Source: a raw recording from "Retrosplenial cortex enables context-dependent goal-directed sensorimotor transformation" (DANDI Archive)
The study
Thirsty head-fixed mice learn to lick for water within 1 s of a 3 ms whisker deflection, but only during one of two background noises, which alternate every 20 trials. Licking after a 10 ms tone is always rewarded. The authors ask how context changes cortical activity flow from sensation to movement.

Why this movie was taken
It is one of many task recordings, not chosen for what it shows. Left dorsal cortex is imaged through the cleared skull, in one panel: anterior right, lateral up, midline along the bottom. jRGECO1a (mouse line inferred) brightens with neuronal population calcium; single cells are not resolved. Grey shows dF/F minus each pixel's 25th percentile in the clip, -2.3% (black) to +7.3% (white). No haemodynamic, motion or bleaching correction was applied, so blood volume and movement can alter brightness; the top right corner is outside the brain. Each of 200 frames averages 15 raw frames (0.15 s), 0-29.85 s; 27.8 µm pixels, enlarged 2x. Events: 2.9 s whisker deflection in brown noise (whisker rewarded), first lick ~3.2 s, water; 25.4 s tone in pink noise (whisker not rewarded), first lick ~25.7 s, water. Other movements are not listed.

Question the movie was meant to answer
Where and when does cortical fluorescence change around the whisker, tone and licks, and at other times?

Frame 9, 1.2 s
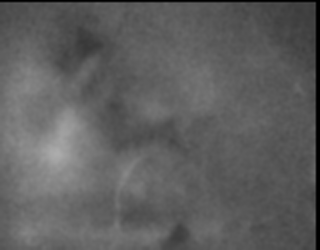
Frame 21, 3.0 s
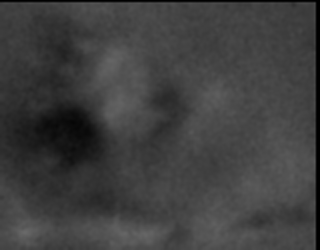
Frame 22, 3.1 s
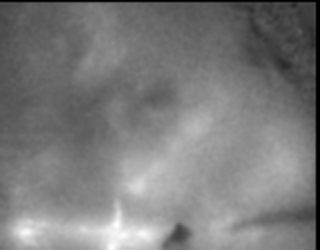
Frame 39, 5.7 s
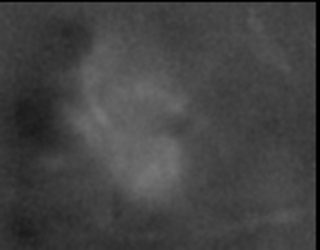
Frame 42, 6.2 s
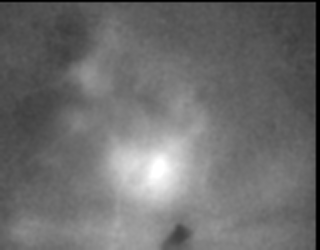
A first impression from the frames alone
Presumed auditory cortex sits in a lasting low before 9.4 s and in a raised state for seconds afterwards. Seen: a rounded low marks or borders the auditory site at 1.2, 2.5 and 3.0 s and again at 4.2-8.6 s, interrupted by the burst at 3.3-3.5 s. The saturating burst at 9.4-9.6 s occurs at or beside this place, and the patch then stays raised until about 13.4 s. The notes treat only the bursts, not this change of level around them. Inference: if the noise switched near 9.4 s, auditory populations may be held down by adaptation to long-lasting brown noise and released by pink noise, then re-adapt. The low after 3.5 s could instead be delayed blood inflow after the burst, but the low before 3 s would need another cause.

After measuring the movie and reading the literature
Hearing cortex stays bright after likely noise switch
In one event in one mouse, the likely hearing area of the cortex flashed at 9.4 s, probably when the background noise changed, and stayed brighter than its surroundings for about four seconds before fading; before that it was darker than its surroundings but not clearly below its own later resting level.

What cannot be tested comes first: this is one event in one mouse, without a switch timestamp, movement record or blood correction, and 0 of 5 other movies contain a switch. The cause therefore stays open.

The mouse hears continuous brown or pink noise that tells it whether whisker touches are worth a lick. The trial at 2.9 s is in brown noise and that at 25.4 s in pink, so a switch lies between. At 9.45 s the presumed auditory site jumps by about 5 points, before most of the cortex follows one frame later. The paper reports auditory activation within 100 ms of context transitions, so this is very probably, but not demonstrably, the switch.

The burst does leave something behind. From 9.9 to 13.4 s the site averages 2.7 points, of which about 1.0 exceeds the surrounding cortex, and it fades over the following seconds. This movie's five largest local up-steps, among 309 positions, all lie around this site at this time. Two lick-related bursts at the same place fall to 1-9% in 0.75 s; this one keeps about 48%, a figure inflated by clipping at its peak. Of 24 burst-like rises at the site across six movies, this has the largest later excess, 1.83; the next, 1.23, occurred in PB178 with no switch. A tail is thus unusual but not exclusive to a switch.

The 'lasting low' holds only as contrast. The site is about 0.55 points darker than its neighbours before 9.3 s, yet its absolute level, -0.1 to 0.7, is not clearly below settled pink noise. Two of five no-switch movies, one from this mouse, also begin with a relative low. Bright neighbours and the per-pixel baseline explain most of it; brown noise holding the area down is not supported.

An onset response followed by seconds of adaptation is my best account of the tail (about 50%). The main rival is arousal or movement: corner flicker shows that the animal probably moved at 9.6-9.75 s, and posterior cortex also rose. But flicker was normal during the plateau, and motor, whisker and retrosplenial sites were lower than before the event. Blood volume is less likely as main cause: in the tdTomato movie this position follows its surround (r 0.99), although large local steps occur elsewhere in it.

The onset is in the source paper. A brief response to changing noise followed by adaptation is known in human cortex (about 0.67 s). What is left is a possible seconds-long local tail, a new case of a known kind, seen once. Averaging over many switches in both directions would decide.

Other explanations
(1) Switch-triggered arousal or movement (30%, may combine). For: flicker at the out-of-brain corner exceeds 1.4x its median at only 3.15, 9.6 and 9.75 s, so the mouse probably moved at the event; cortex-wide brightening; two posterior sites also rise (1.14 to 2.03, 1.43 to 1.96). Against: corner flicker is normal during the plateau; motor, tongue/jaw, whisker and retrosplenial sites are lower at 9.9-13.4 s than at 3.9-9.3 s; the 3.3 s lick burst with flicker leaves no local tail. (2) Blood volume (15% as main cause). For: no correction; the tdTomato clip swings by several points and has local steps up to 2.35 at its anterior edge. Against: at the auditory position tdTomato follows its surround (r 0.99; local step at most 0.23), and delayed inflow should darken the image (established knowledge, not tested here). Inflow could deepen the dark disk after 3.5 s. (3) Indicator decay: disfavoured; other bursts at the site fall to 1-9% in 0.75 s. (4) Chance spontaneous fluctuation (5%): local steps above 1.0 occur at 3-17 of 309 positions in each other movie, up to 1.53 in jRGECO1a clips, but not at this site. (5) For the low: neighbours raised early plus the per-pixel 25th-percentile baseline, set mostly by the dim later half (about 60%); sustained auditory inhibition by brown noise about 8%.

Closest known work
Nearest: PMC13313688 (opened): same dataset, auditory activation at the context switch; left as new is only the seconds-long local tail, seen once. PMC6555798 (opened, passages): human auditory cortex gives a transient averaging 670 ms after each change of background noise, then adapts; same kind of event, shorter, electrophysiology with speech. PMC4978722 (opened, passages): anaesthetised rat auditory cortex carries decodable sustained activity during 30 s tones although averaged amplitude adapts within hundreds of milliseconds; other stimulus, no clear amplitude plateau. PMC13399537 (opened, passages): tone coding in continuous noise in mouse; no switch-aligned level found. PMC13326863 (opened, passages): sound-triggered whisking accompanies auditory cortex activity; bears on the movement rival. PMC9829473 (not opened, abstract only): review of auditory adaptation.

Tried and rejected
Absolute 'low state' in brown noise: not supported; -0.09 at 1.2-3.1 s against -0.07 at 26-30 s. Could processing create it? Averaging 15 frames (0.15 s) and 0.8 px smoothing cannot make a 4 s plateau. Subtracting a per-pixel 25th percentile shifts each pixel by a constant: it cannot create the change at 9.4 s but can set the sign of a local 'low'. The 30 s excerpt gives no long-term baseline. Clipping lowers the 9.6 s peak, not the plateau. No haemodynamic or motion correction: can contribute. Global brightness alone: residual after regression on surround is +0.74 to +1.0 at 9.9-13.4 s. ROI choice: three centres give the same signs. Correction to my first draft: the corner patch is not clipped black (0% clipped); it was re-measured and shows brief flicker at 3.15 and 9.6-9.75 s. Against me: local steps as large exist at other positions in PB178 (1.53) and tdTomato (2.35), and one no-switch auditory burst (PB178, 13.65 s) has an excess of 1.23 afterwards. Literature searches match titles and abstracts only and found no seconds-long tail after a noise switch.

